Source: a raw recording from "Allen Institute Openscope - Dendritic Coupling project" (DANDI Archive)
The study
Awake head-fixed mice, free to run on a wheel, watched Gabor-patch sequences and natural movies, first habitual and in later sessions with violated patterns. A dual-beam two-photon mesoscope imaged two depths of a visual cortical area at once, to ask whether coupling between apical dendrites and cell bodies depends on how well visual input matches predictions.

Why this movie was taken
It is one recording of many, not chosen for what it shows, and may be uneventful. Male mouse 631188 (Rbp4-Cre;Camk2a-tTA;Ai93, 150 days old), lateromedial visual area; GCaMP6f in layer 5 pyramidal neurons, brighter when calcium rises with activity. Left panel: nominal depth 20 µm, aimed at apical dendrites; right: 300 µm, aimed at cell bodies. A bright cell can ghost at the same spot in the other panel (crosstalk). Gabor sequences ('rotate' block) run throughout: four 0.3 s images then 0.3 s blank, every 1.5 s; surprise sequences 7.8-13.6 s and 28.9-34.6 s. Mean running speed is 0 cm/s in every 2.2 s bin. The clip is 160 frames over 0-44.41 s, about 0.28 s apart, each averaging 3 raw frames (10.7 Hz), so single images are barely resolved. Motion-corrected and denoised by the authors; contrast fixed separately per panel, gamma 0.7; shrunk, possibly rotated or mirrored; scale not recorded.

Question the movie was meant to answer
Does fluorescence in each plane change over time, where, and does any change relate to regular or surprise sequences or to the other plane?

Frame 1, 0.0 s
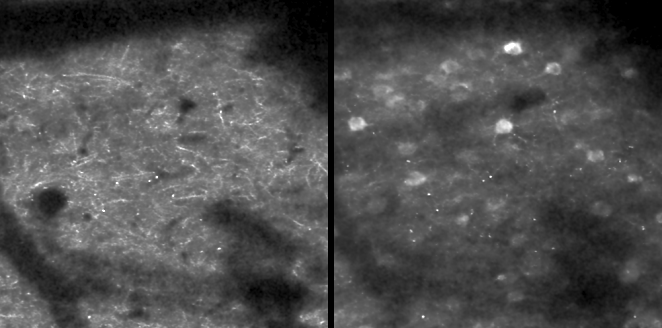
Layer 5 pyramidal neurons collect feedforward input on their basal dendrites and, through a long apical dendrite, sample feedback and other long-range input in a tuft near the pia. Work elsewhere shows that tuft calcium spikes can promote somatic bursts and that back-propagating spikes can invade the tuft, so coupling runs both ways. The experiment asks whether that coupling shifts when a familiar Gabor sequence is violated. The mouse is awake and still, so running should not drive changes.

In the superficial plane, GCaMP6f fills a dense mesh of thin processes, probably mostly tuft branches, around vessels left dark because blood carries no indicator. In the deeper plane, scattered somata stand out from diffuse neuropil. Several are rings because the indicator is largely kept out of the nucleus, and the cell below the dark vessel sends out short basal dendrites. Three or four somata are much brighter than the rest, which could mean recent spiking, high resting calcium or strong expression; one frame cannot separate these.

Many sharp puncta sit at matching spots in both planes, so they are probably crosstalk from superficial processes rather than shared activity. No soma can yet be matched to its own tuft.

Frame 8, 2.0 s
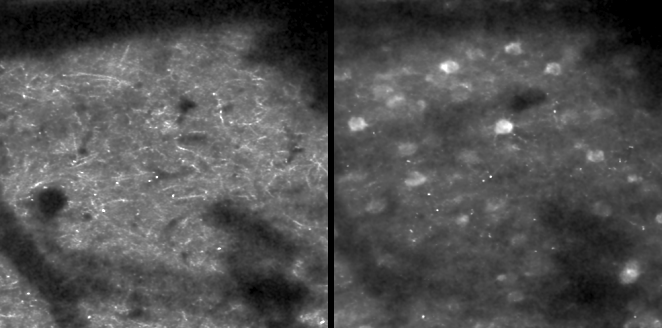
Individual layer 5 neurons fire at different moments while the regular sequence repeats. The topmost soma fades from its initial brightness by 0.6 s, so that brightness was largely a decaying calcium transient. The soma below the vessel brightens briefly at 0.3 s but stays bright with its basal dendrites visible, and the bright soma at the opposite edge hardly changes, which fits high resting signal or expression.

A neuron near the topmost one jumps by 0.6 s, decays, then rises again at 2.0 s. Another, previously faint, flares by 1.1 s and fades, and one near the lower vascular shadow brightens sharply at 2.0 s. Rises within a frame or two and slower decay fit spike-driven calcium entry followed by clearance and indicator unbinding. The repeat after about 1.4 s is close to the sequence period, but two rises cannot establish stimulus locking.

In the tuft plane, a compact spot about three soma widths from the first flaring neuron brightens with it at 0.6 s and is almost gone by 1.1 s, with no matching spot beneath it that would suggest crosstalk. It could be a dendrite of that cell crossing the plane, but it stays dark at the second rise, and one coincidence is weak evidence.

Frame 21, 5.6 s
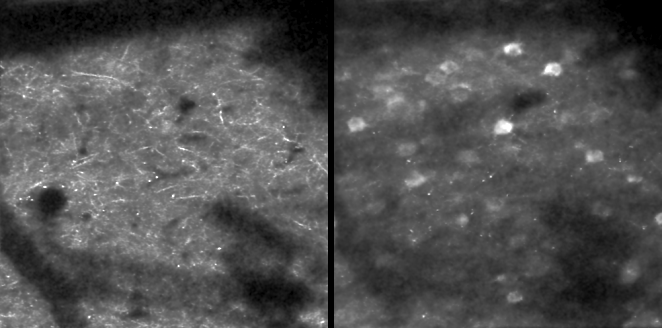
Layer 5 neurons keep firing separately while the familiar sequence repeats, before any surprise. The soma below the vessel shows the strongest event: GCaMP6f reaches display saturation by 2.5 s and is still there at 3.1 s, then declines toward its bright baseline by 4.5 s. This fits a burst of spikes followed by calcium clearance, on top of high resting signal or expression. A faint patch in the tuft plane brightens at almost the same spot and fades with it, so it is probably crosstalk rather than tuft invasion.

The neuron near the lower vascular shadow dims by 3.9 s, and one near the bottom edge flares at 5.0 s and is already fading at 5.6 s. The topmost soma and its neighbour then rise together at 5.6 s, perhaps through shared input or by chance. A thin tuft process beside a branching vessel also brightens then, but one frame cannot link it to either cell. With sequences every 1.5 s, these scattered onsets show no common stimulus-locked response.

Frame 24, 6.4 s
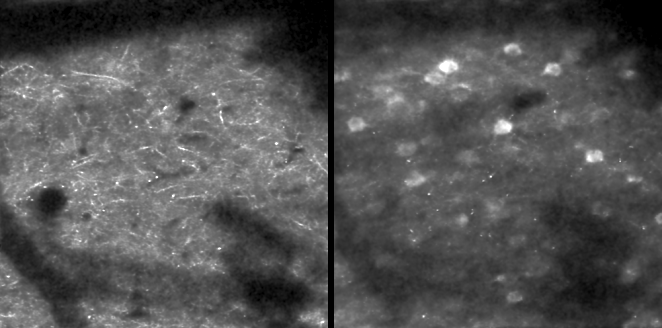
Layer 5 activity passes to different neurons while the sequence is still regular. The topmost soma and its neighbour, which rose together, both wane by 6.4 s; the neighbour peaks at 5.9 s and falls sharply by 6.1 s, suggesting short spike bursts followed by calcium clearance. A dim soma near the upper edge brightens briefly at 6.1 s. At 6.4 s the upper of two adjoining ring-shaped somata, the same neuron that flared at 0.6 and 2.0 s, fires again, and the soma farther along, beyond the vessel, also brightens. The flaring cell's partner rises only slightly, perhaps from spilled light.

Counting back from the surprise onset, a familiar sequence should start near 6.3 s, so these two rises at 6.4 s could reflect a visual response; the topmost pair had begun by 5.6 s, too early for that onset.

In the tuft plane, the compact spot that lit with the upper pair cell at 0.6 s lights with it again, having stayed dark when the cell fired at about 2.2 and 4.2 s. That makes it a candidate dendrite of this neuron, reached by some bursts only; in V1 layer 5, about 40% of somatic events fade before the tuft (PMC6974354). A thin process at the side edge also brightens from 6.1 s, with a faint deep match that is probably crosstalk, and the process beside the branching vessel has dimmed.

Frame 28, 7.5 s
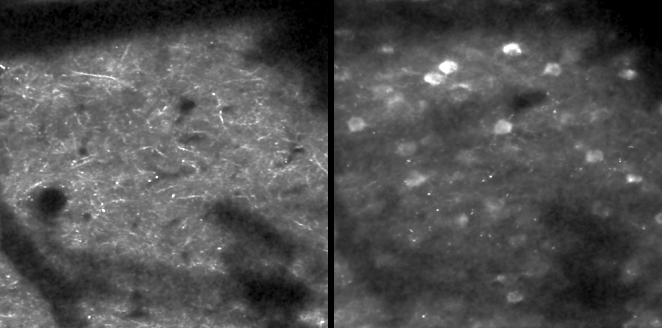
Several tuft branches take up calcium almost together: by 6.7 s a long process, a forked one in mid-field, a segment beside a small vessel and another near the far edge brighten. Most stay bright at 7.0 s and fall by 7.3 s, while the long branch is still raised at 7.5 s. One neuron's tuft could be firing a dendritic spike or being invaded by somatic spikes, but shared input to several cells would look similar. In V1 layer 5, calcium events confined to one branch are rare (PMC6974354), which favours one or a few whole tufts. Thin streaks at matching deep positions are probably crosstalk.

Among visible somata, a far upper cell rises at 6.7 s and peaks at 7.0 s, matching the branches best, but a single event cannot prove ownership. The upper pair cell and its candidate dendrite rose one frame earlier; that spot fades by 7.3 s although the soma is still saturated. Its partner rises sharply at 7.0 s and peaks by 7.3 s, too late to lead the flare and too strong for spilled light.

The whole field is more active now: diffuse signal in both planes peaks at 6.7 s, nearly 10% above its usual level, with a dozen somata bright. The topmost soma ramps up from 7.3 to 7.5 s, before the surprise at 7.8 s, so violation cannot be its cause.

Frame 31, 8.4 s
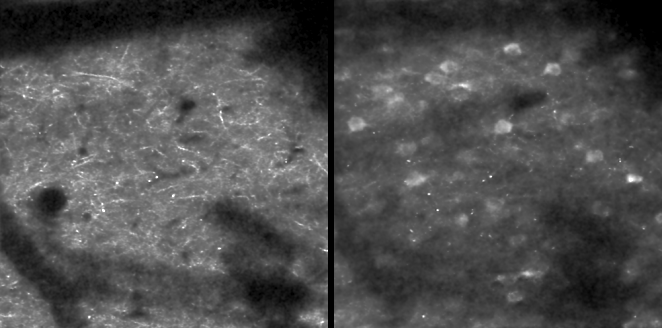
The first surprise sequence begins as several layer 5 neurons are clearing calcium from earlier firing. The topmost soma and both cells of the adjoining pair dim through 7.8 and 8.1 s, and by 8.4 s the pair are faint rings again. This stepwise fall fits spikes that largely stopped by about 7.5 s, so surprise need not have silenced them. The diffuse signal in both planes was likewise already falling from its 6.7 s peak.

Different neurons then take over. By 8.1 s a crescent beside the pair, probably a soma or dendrite clipped by the imaging plane, brightens, and the small soma at the side edge, which had been climbing since about 6.4 s, steps up further. At 8.4 s an elongated cell or dendrite near the bottom flares, with no obvious tuft-plane counterpart. The side-edge cell's activity began before the surprise. The crescent's rise comes soon after sequence onset, but ordinary Gabor onset or ongoing activity would explain it equally well, and we are not told which image breaks the pattern.

The tuft plane shows no broad response like the 6.7 s flare, so nothing here ties surprise to dendritic coupling.

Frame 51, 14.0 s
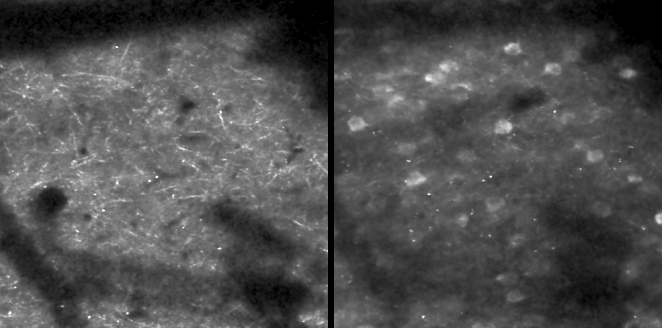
Layer 5 neurons keep taking turns through the surprise block, and the diffuse signal in both planes stays nearly flat, so no shared population response is visible. The small soma at the side edge has a large event: GCaMP6f saturates at 9.2 s, stays high at 10.3 s and falls back by about 12 to 13 s. GCaMP6f usually decays within about a second after a few spikes, so this cell probably kept firing. The crescent beside the pair also stays active, with repeated peaks until about 11.2 s, whereas the elongated bottom cell is already dim by 9.2 s and the topmost soma is only briefly brighter then.

An upper-edge soma flares at 12.0 s, its strongest of several small events, and is gone by 13.1 s. The topmost soma then fires its own strong burst at 13.4 s and is fading by 14.0 s. One cell of the pair rises at 13.1 s and its partner by 14.0 s, again staggered, as around 7 s. That earlier staggered firing came during regular sequences, so violation is not required. A far upper soma peaks at 13.7 s, as the block ends, and one at the very edge at 14.0 s.

The tuft plane shows only isolated segments brightening, with no widespread flare.

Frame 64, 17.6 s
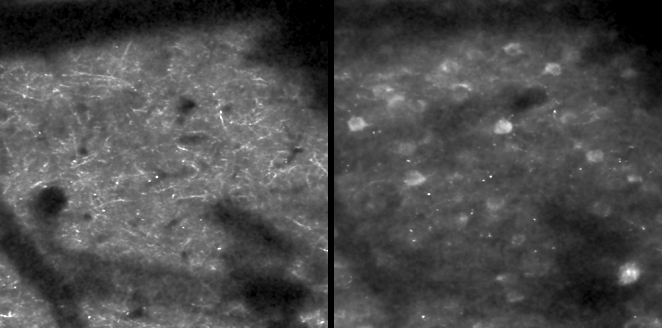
The brightening just after the surprise block passes quickly: by 14.5 s the paired neurons, the far upper soma and the one at the very edge have all faded, as expected if each fired a short burst and then cleared its calcium. When regular sequences resume, several layer 5 neurons fire together. The crescent beside the pair reaches display saturation at 15.6 s as the bright soma at the opposite edge rises, and the soma below the vessel peaks a frame later; all are much lower by 16.5 s. Diffuse signal in both planes also peaks then, 6 to 10% above its usual level, so this is a broader active moment, probably neuropil driven by shared input. The same three cells rise again, more weakly, at 17.0 s.

Between 17.0 and 17.6 s a neuron beside the lower vascular shadow jumps from a dim blur to one of the brightest cells. It is probably the one active at 2.0 s.

Extrapolating the 1.5 s cycle, the crescent's rises at 8.1, 15.6 and 17.0 s all fall about 0.2 to 0.3 s after sequence onset, with and without surprise. That could be an occasional visual response, but not one that requires violation. The tuft plane shows no distinct branch event to match.

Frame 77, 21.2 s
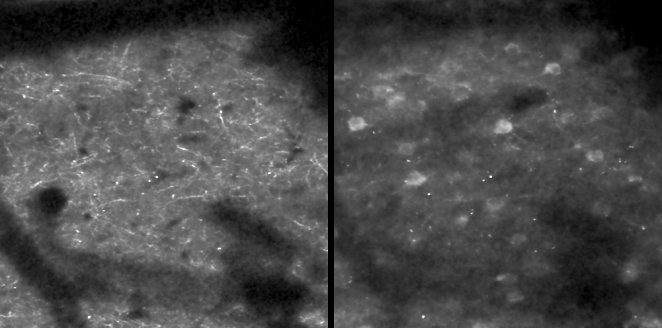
The lower-shadow neuron's burst ends quickly: much of its GCaMP6f signal is gone by 18.2 s and it is a dim blur by 18.7 s, as expected if spiking stopped and calcium was cleared. Two other layer 5 neurons take over almost together: an upper soma nearer the vessel flares at 18.2 s, and the persistently bright mid-field soma brightens at 18.2 to 18.4 s. Both decline by about 18.7 s. A small cell near the bottom then flares briefly at 19.0 s.

At 20.1 s the bright soma at the opposite edge and the crescent rise together, then fall by 20.7 s. They also rose together at 15.6 and 17.0 s and weakly at 18.7 s, so these two probably share input. The edge soma had looked steady early on, so it evidently spikes on top of a high resting signal or strong expression.

Extrapolating the 1.5 s cycle, 20.1 s is again about 0.3 s after sequence onset. The crescent thus repeats its earlier timing, strengthening the case for an occasional visual response, here to a regular sequence. By 21.2 s the deep plane is quieter, diffuse signal in both planes is falling, and the tuft plane shows no clear counterpart to these flares.

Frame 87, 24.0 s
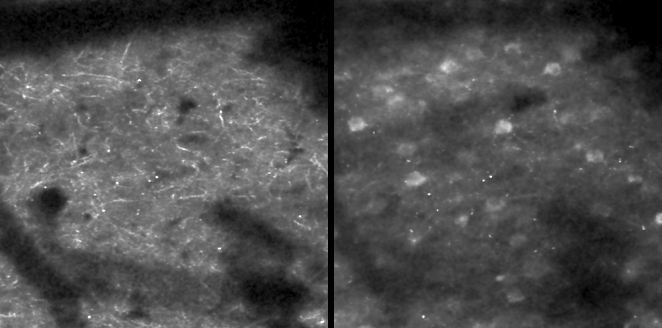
Layer 5 firing becomes sparse, then passes to other cells, all within regular sequences. The soma below the vessel brightens by 21.5 to 21.8 s, is already fading at 22.1 s and is back near its bright baseline by 22.6 s. This fits a brief burst of spikes followed by clearance, much shorter than its event around 3 s. A dim cell at the lower corner flares near 22.3 s; after that no soma stands out until after 23.5 s. Diffuse signal in both planes falls to a trough through the same spell, so the lull is shared by the network, and the repeated Gabors do not reliably recruit the visible cells.

By 24.0 s activity returns in several places at once: the upper cell of the adjoining pair flares, a neighbour rises faintly, a soma clipped by the side edge brightens sharply, and diffuse signal steps up in both planes. The cycle places this late in a sequence, near its last image or the blank, unlike the crescent's early timing. A change of internal state or shared input is possible, but pupil size is not shown.

The tuft plane shows no broad flare. One short segment brightens near 22.1 s. A punctum brightens at 24.0 s with a small deep match, so crosstalk is likely and it gives no evidence of coupling.

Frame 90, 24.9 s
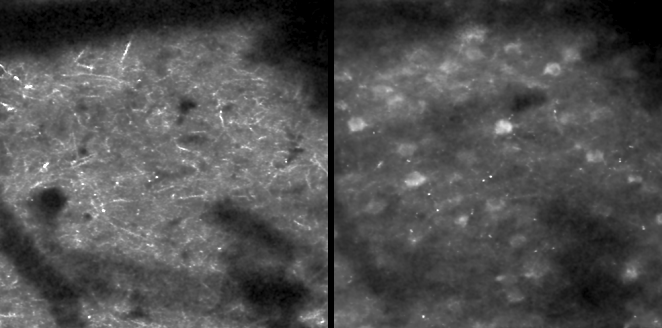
Several tuft branches take up calcium together again, the clearest multi-branch event noted since 6.7 s. Processes at the side edge and a long branch near the upper margin begin to brighten at 24.6 s and are much brighter by 24.9 s, joined by a short neighbouring branch and a segment above the large round vessel. The separated pieces could belong to one neuron's tuft, through a dendritic spike or somatic back-propagation, or to several cells sharing input. Faint spots at matching deep positions are probably crosstalk.

Among deep cells, the upper cell and the edge cell that flared at 24.0 s fade, while the upper cell's neighbour peaks at 24.3 s. A cell near the lower vascular shadow brightens from 24.6 s. A feathery cell at the upper edge, beyond the topmost soma, rises at 24.6 s and peaks at 24.9 s, so it matches the branches best; but a single shared event cannot prove that it owns them. Diffuse signal is also raised in both planes, so the tuft event again falls in a broadly active period.

The extrapolated sequence onset is about 24.4 s, so both tuft events began within roughly 0.4 s of a regular onset. Visual drive is possible; surprise is not required.

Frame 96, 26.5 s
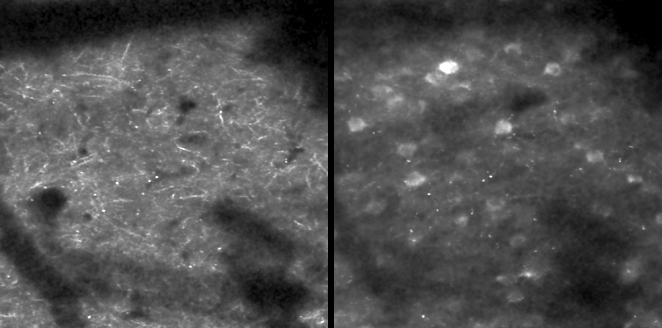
The tuft event is brief: calcium in the multi-branch set is falling by 25.1 s and mostly back to baseline by 25.4 s. The feathery upper-edge cell decays with it but more slowly, which keeps it the best candidate owner. A different set of tuft segments, near the lower margin, then brightens at 25.4 to 25.7 s. Activity is widespread by now, with about a dozen somata raised at 25.7 s: a lower ring-shaped soma peaks around 25.1 to 25.4 s, two upper somata brighten at 25.4 s, the lower-shadow area brightens at 25.7 s, and a small lower cell flares at 25.7 to 26.0 s.

A much stronger burst follows. The upper cell of the adjoining pair, barely visible at 26.0 s, reaches GCaMP6f saturation by 26.3 s and stays there at 26.5 s. Its partner also rises at 26.3 s but is already dimming at 26.5 s, so it probably has its own shorter transient rather than just spilled light. A slender process beside them brightens earlier, by 26.0 s.

The compact tuft-plane spot that lit with this cell at 0.6 and 6.4 s lights again at 26.3 s, strengthening the case that it is this neuron's dendrite. The long and forked branches of the 6.7 s flare stay dark, so they probably belong to other cells. The extrapolated onset is about 25.9 s, so drive by a regular sequence is possible.

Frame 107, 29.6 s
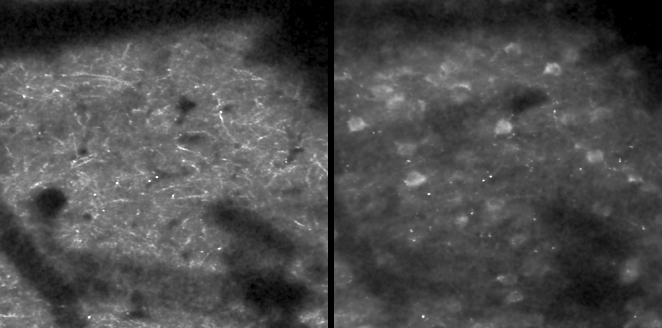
The upper cell of the adjoining pair fires twice during regular sequences. Its saturated GCaMP6f signal has mostly cleared by 27.1 s, then it rises again at 27.7 s, peaks near 27.9 s and is dim by 28.5 s. The extrapolated onsets are about 25.9 and 27.4 s, so both rises come roughly 0.3 to 0.4 s into a familiar sequence. That fits a response to one of its Gabors, although two events could coincide by chance. A neuron beside the lower vascular shadow peaks with the second burst but decays more slowly, probably because it keeps spiking.

The compact tuft-plane spot also lights twice, falling by 27.1 s and peaking again at 27.9 s. All its clear rises so far came with this soma, although some weaker somatic events left it dark. That is the best sign here of a soma coupled to its own dendrite, probably through back-propagating spikes; frames this slow cannot show which led.

Surprise sequences start at 28.9 s. At 29.0 s the persistently bright mid-field soma and a small cell near the far upper edge brighten, and the crescent follows at 29.3 s; the first two fade by 29.6 s. This is too close to onset to credit a violation, and the violating image is unknown. The upper pair cell shows no third burst.

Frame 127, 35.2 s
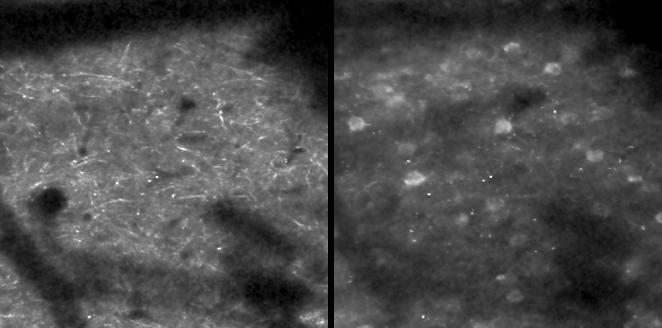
Layer 5 activity stays sparse through much of the second surprise block, with one brief burst of tuft activity. One faint neuron beside the persistently bright mid-field soma is active at 30.4 s and back to baseline by 31.6 s, probably a short spike burst followed by calcium clearance. A surprise sequence starts at about 30.4 s, so this rise probably began before it.

At 32.1 s, about 0.2 s into the third surprise sequence, several separate tuft segments near the far side brighten together and most are gone by 32.4 s; a process at the opposite corner lights from 31.8 s. The deep plane shows only weak matches under most of them, as crosstalk would. Diffuse signal rises in both planes. A neuron beside the lower vascular shadow peaks at 31.8 s, a cell beyond the vessel brightens at 32.4 s and the upper pair cell at 32.7 s; none can be assigned the branches. This multi-branch event follows a surprise onset, but similar ones came in regular sequences, so it shows no surprise effect by itself.

Surprise ends at 34.6 s. At 35.2 s, about 0.3 s into the next regular sequence, the topmost soma, a far upper cell and a cell clipped by the side edge are bright, again without needing a violation.

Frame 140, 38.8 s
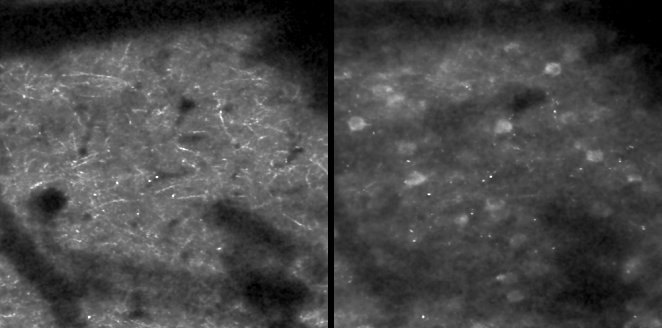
With regular sequences back, layer 5 activity narrows to a few brief, separate events. The topmost soma and the cell clipped by the side edge fade by about 36.3 s, so the activity at 35.2 s did not persist. By 35.8 s the soma below the vessel brightens, then returns to its usual high baseline by 36.3 s, as expected from a short burst followed by calcium clearance.

Beside the lower vascular shadow, GCaMP6f rises at 35.8 s and falls by 36.3 s, then rises more strongly at 37.7 s and is mostly down by 38.8 s. The second flare is centred about half a soma away from the first, so two adjoining neurons may be taking turns; earlier notes perhaps merged them into one cell. The extrapolated cycle puts these bright moments about 0.9 s and 1.3 s into a regular sequence, so they show no fixed stimulus timing.

The tuft plane stays without a clear multi-branch flare, giving no evidence that these somatic bursts invaded the sampled tufts.

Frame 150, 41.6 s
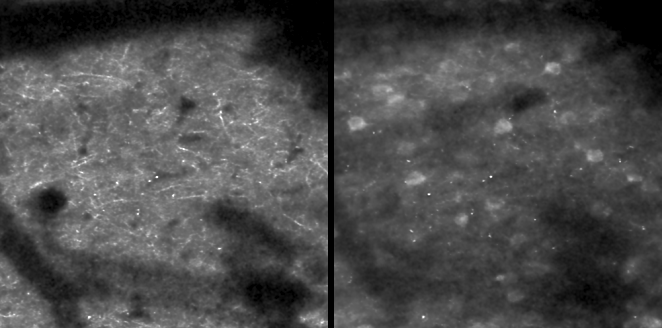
Layer 5 neurons are nearly silent. Two regular sequences begin in this interval, at about 39.4 and 40.9 s by the extrapolated cycle, yet the only clear somatic transient is a small one in a dim cell at the lower corner, at 40.2 to 40.5 s. It is probably the cell active near 22.3 s, and it rises about 0.8 s into a sequence. As in the quiet spell around 23 s, the familiar Gabors do not reliably recruit the visible neurons, which probably reflects sparse firing or visual preferences these images do not match.

The lull also helps separate resting signal from spiking. The soma below the vessel, the one at the opposite edge and the mid-field soma all hold nearly steady brightness, so high resting calcium or strong expression is more likely than ongoing bursts. The topmost soma is now dim, so its earlier brightness came mainly from transients. The brighter tuft branches likewise keep their pattern, so their contrast here probably reflects expression and how they lie in the plane.

Diffuse signal in both planes creeps up by several percent from its low near 39 s, so the neuropil still changes while somata are quiet. With no multi-branch tuft event, the interval cannot test coupling.

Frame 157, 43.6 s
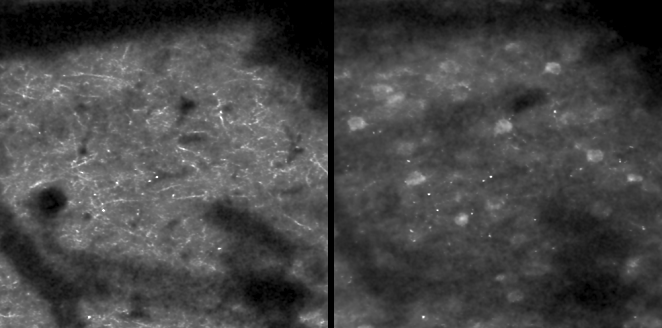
The lull ends with a few brief layer 5 events. A small round soma in mid-field is at baseline at 42.5 s, flares by 42.7 s, is near GCaMP6f saturation at 43.0 s, dimmer at 43.3 s and mostly back by 43.6 s. Such a fast rise and fall fits a few spikes that stopped quickly, followed by calcium clearance. Its adjoining neighbour had brightened more weakly at 41.9 s and was fading by 42.2 s, so these two cells fire at separate times. The soma beyond the vessel brightens with the round cell at 42.7 s, and a neuron beside the lower vascular shadow peaks at 43.3 s and is already fading at 43.6 s.

The extrapolated regular onset is about 42.4 s, which puts the first two rises within about 0.3 s of it. A visual response is possible, but the round cell stayed quiet through the preceding sequences. Diffuse signal in both planes peaks at 41.9 and 42.7 s and then falls by roughly 10% by 43.6 s, so these bursts sit in another shared active moment.

The tuft plane shows no multi-branch flare. A punctum there brightens at 43.6 s, as it did around 24 s, with a match in the deep plane, so it is probably crosstalk, not evidence that the burst reached a tuft.

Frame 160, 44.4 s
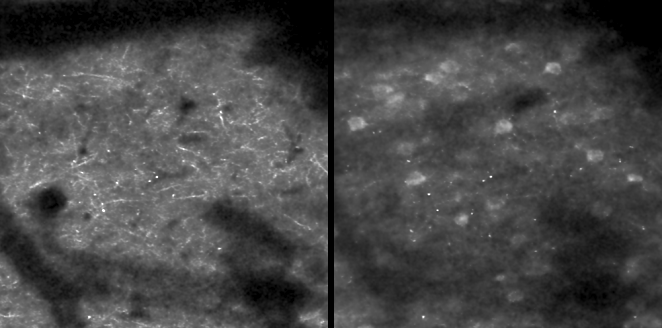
One upper layer 5 neuron, the lower cell of the adjoining pair, begins a new event as the recording ends: GCaMP6f stays near baseline through 44.1 s, then rises in a single step by 44.4 s. This fits the onset of a short spike burst; its decay falls outside the movie. Its ring-shaped partner barely changes, so spilled light could explain its slight gain. The extrapolated regular onset is about 43.9 s, so visual drive is possible but untested by a single event. The neuron beside the lower vascular shadow fades after 43.6 s, so its transient was already ending, and the round mid-field cell settles toward baseline. Diffuse signal in both planes is at one of its lowest levels.

The tuft plane shows no multi-branch flare. Over the whole clip, somatic firing is sparse but clusters in periods when the diffuse signal is high in both planes, in regular and surprise blocks alike. Multi-branch tuft events came in regular sequences at 6.7 and 24.9 s and in a surprise sequence at 32.1 s. One tuft-plane spot followed the strongest bursts of the upper pair cell, all in regular sequences, so it suggests coupling in one neuron but cannot show whether surprise alters it.

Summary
Layer 5 pyramidal neurons combine feedforward input near the soma with feedback and other long-range input to their apical tufts. Other work shows that tuft calcium spikes can promote somatic bursts and that somatic spikes can invade tufts; in V1 layer 5, nearly all tuft events appear at the soma, but about 40% of somatic events fade before the tuft (PMC6974354). Here GCaMP6f shows sparse firing: single somata brighten within a frame or two, then usually fade over about a second, consistent with short spike bursts and calcium clearance. The cell below the vessel saturates around 3 s, an adjoining pair around 7 s, a side-edge cell at 9.2 s, and the pair's upper cell again at 26.3 s. Firing is not fully independent: diffuse signal in both planes rises and falls together by up to about 10%, high near 6.7, 15.6 and 24–29 s and low near 23 s and at the end, and more somata fire when it is high. Several tuft branches brighten together near 6.7, 24.9 and 32.1 s. A compact tuft-plane spot lights only with strong bursts of the pair's upper cell, at 0.6, 6.4–6.7, 26.3 and 27.9 s.

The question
The movie answers this partly. Fluorescence clearly changes in both planes: in scattered somata (0.0, 7.5, 26.3 and 43.0 s), in separate tuft branches (6.7, 24.9 and 32.1 s) and in the diffuse signal of both planes. No distinct shared response to surprise is visible: somata fire in regular and surprise blocks alike, and multi-branch tuft events fall in both. The crescent-shaped cell keeps a loose time relation to sequence onset, regular or surprise. On coupling, the compact spot is a likely dendrite of one soma, reached by its stronger bursts; no deep-plane match lies beneath it, so crosstalk is unlikely. Its events all fall in regular sequences, so the clip cannot say whether surprise alters coupling. Many other matches between planes are probably crosstalk. Two short surprise blocks cannot exclude a small effect. Over days, other work in V1 found that somata become less and apical dendrites more sensitive to pattern violations (PMC10860604).

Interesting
1. A spot in the tuft plane, about three soma widths from the pair's upper cell, lights with four of that cell's bursts and stays dark in its events near 2.2, 4.2 and 24.0 s. It may be an apical dendrite that only stronger bursts invade. Confidence is moderate, since no connection is traced. Compare their unmixed traces over the full session, split by regular and surprise sequences, and trace the dendrite in a stack.

2. The crescent-shaped cell or dendrite peaks at 5.0, 8.1, 11.2, 15.6, 17.0, 20.1, 26.3, 29.3 and 32.4 s, mostly 0.2 to 0.5 s after an estimated onset, and often together with the bright edge soma. They may share an unreliable input driven by an early Gabor. Confidence is moderate: most sequences fail, and the crescent has other peaks near 9–10 s. Align many trials to image onset, compare with shuffled times, and record pupil size to test whether arousal gates the response.

3. Diffuse signal in both planes fluctuates together, and the largest tuft events fall when it is raised. In mouse V1, neuropil fluctuations are coherent over at least 200 µm (PMC5519560), so shared input or arousal is a plausible cause, with some crosstalk; slow changes in light or blood could add. The co-fluctuation is fairly certain, the cause is a guess. Test it against pupil size and face movement, with a calcium-insensitive second label as control.

